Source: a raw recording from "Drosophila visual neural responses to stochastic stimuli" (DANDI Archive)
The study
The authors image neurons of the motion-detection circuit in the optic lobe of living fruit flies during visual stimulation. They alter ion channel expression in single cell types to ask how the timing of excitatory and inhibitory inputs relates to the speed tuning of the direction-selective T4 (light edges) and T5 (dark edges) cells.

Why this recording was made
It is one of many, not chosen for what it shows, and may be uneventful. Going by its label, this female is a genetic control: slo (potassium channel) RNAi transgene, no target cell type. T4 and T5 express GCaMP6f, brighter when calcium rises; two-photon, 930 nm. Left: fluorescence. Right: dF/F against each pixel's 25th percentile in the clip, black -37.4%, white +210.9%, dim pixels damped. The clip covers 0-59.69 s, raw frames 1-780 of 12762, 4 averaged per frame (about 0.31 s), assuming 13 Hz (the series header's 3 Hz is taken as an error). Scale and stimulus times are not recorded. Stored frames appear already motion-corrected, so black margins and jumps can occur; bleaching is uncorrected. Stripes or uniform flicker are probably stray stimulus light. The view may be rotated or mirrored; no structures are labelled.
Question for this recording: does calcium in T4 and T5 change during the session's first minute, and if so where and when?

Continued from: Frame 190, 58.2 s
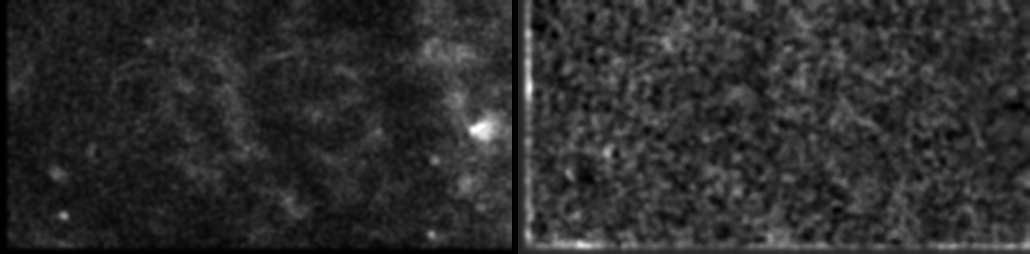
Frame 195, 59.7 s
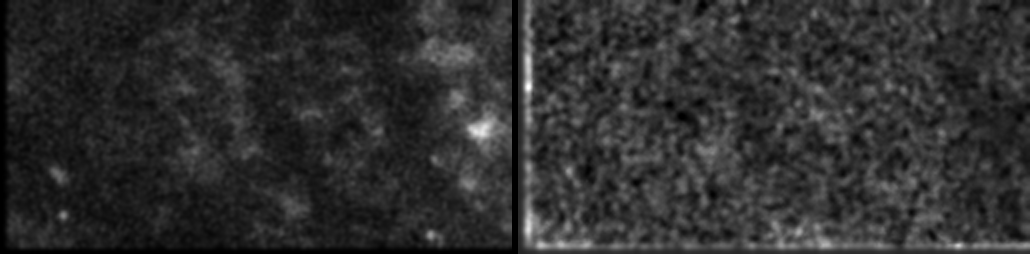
The T4/T5 neurites end the minute near resting calcium, apart from one small event beside the lower strip as the scene brightens for a third time. There, on the side away from the large bodies, GCaMP6f brightens in one compact site at 59.4 s and is almost gone by 59.7 s. The background glow has been rising since about 56.6 s, other control flies become active at this stage, and the site lies within the middle patch that fired at 12.3 s. A terminal or dendritic branch driven by a light edge is therefore plausible, but so rapid a loss from one frame leaves noise or slight movement possible. A faint diffuse rise around the site goes little beyond the glow.

The curved fibres near the upper strip fade by 59.7 s while the lower paired spot weakens, suggesting that the tissue is still changing depth.

Across the clip, the 34.2 s rise just beyond the lower strip remains the clearest calcium response, followed by the 12.3 s event. Both occur as the background glow climbs, and both sweep across the neuropil, so moving light edges probably drove them. Directional tuning cannot be assigned, because the stimulus itself is not recorded.

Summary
T4 and T5 neurons compare excitatory and inhibitory inputs arriving with different delays. In other work, T4 responds to moving brightness increments and T5 to decrements (PMC5582866), and GCaMP6f reports the resulting calcium entry. In this genetic control, most neurites stayed near resting calcium. An even background glow, probably stray screen light, rose at about 9–13 s, fell at 20–25 s, rose at 33–34 s, fell from 46 s and rose again from 57 s. Calcium events accompanied the first two rises. At 11.7 s a patch near the lower margin brightened, then neurites beyond the strip's lower end and a middle patch at 12.0–12.3 s, then two band sites at 12.9 s; all was nearly over by 13.5 s. At 33.2 s an arc and a corner patch brightened, at 33.5 s the lower strip and its neighbours, and at 33.8–34.2 s a small arbor that passed the dF/F range, followed by a spot at the lower margin at 34.5 s. The thin process and the sites that appear with it at 24–27, 29–32 and 48–55 s came and went mostly with focal depth.

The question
Largely answered for place and time. GCaMP6f-expressing neurites, presumably T4/T5, gain calcium in two brief sweeps, at 11.7–13.2 s and 33.2–34.8 s, strongest in the arbor beyond the lower strip at 34.2 s. Confined groups brighten in turn while the tissue edges, paired spots and large bodies stay nearly steady. Visual drive is probable: both sweeps coincide with a brightening glow, and four other control flies show T4/T5 activity at the same stages of the session, though the stimulus itself is not recorded. Light edges would favour T4, but the movie cannot separate T4 from T5 or identify layers. No equally clear response accompanies the dimmings. Sites beside the lower strip near 26 and 46–52 s, and the site at 59.4 s, are weaker candidates.

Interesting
1. The two sweeps ran in opposite orders, inward from the lower margin at 12 s and out toward it at 34 s. Two other control flies show a similar reversal, so edges moving in opposite directions may have crossed the same retinotopic map. Confidence is moderate. Logged stimuli and layer markers, with edges shown in each direction, would test this.

2. Brightening produced clear events here but dimming did not, whereas other controls responded to both. This plane may hold few dark-edge terminals with the right tuning, or movement may have hidden them. Confidence is low. Repeated light and dark edges at several depths, with a calcium-insensitive marker, would separate these.

3. The strongest signal fell to about 15% within 0.6 s, quicker than the half-decay near 0.43 s reported in fly larval motor terminals (PMC4846379) but similar to other controls here. Calcium entry may end abruptly as the edge passes, perhaps through inhibition. I am unsure. Voltage imaging with inhibition blocked would help; comparing slo knockdown in T4/T5 would test the channel's contribution.

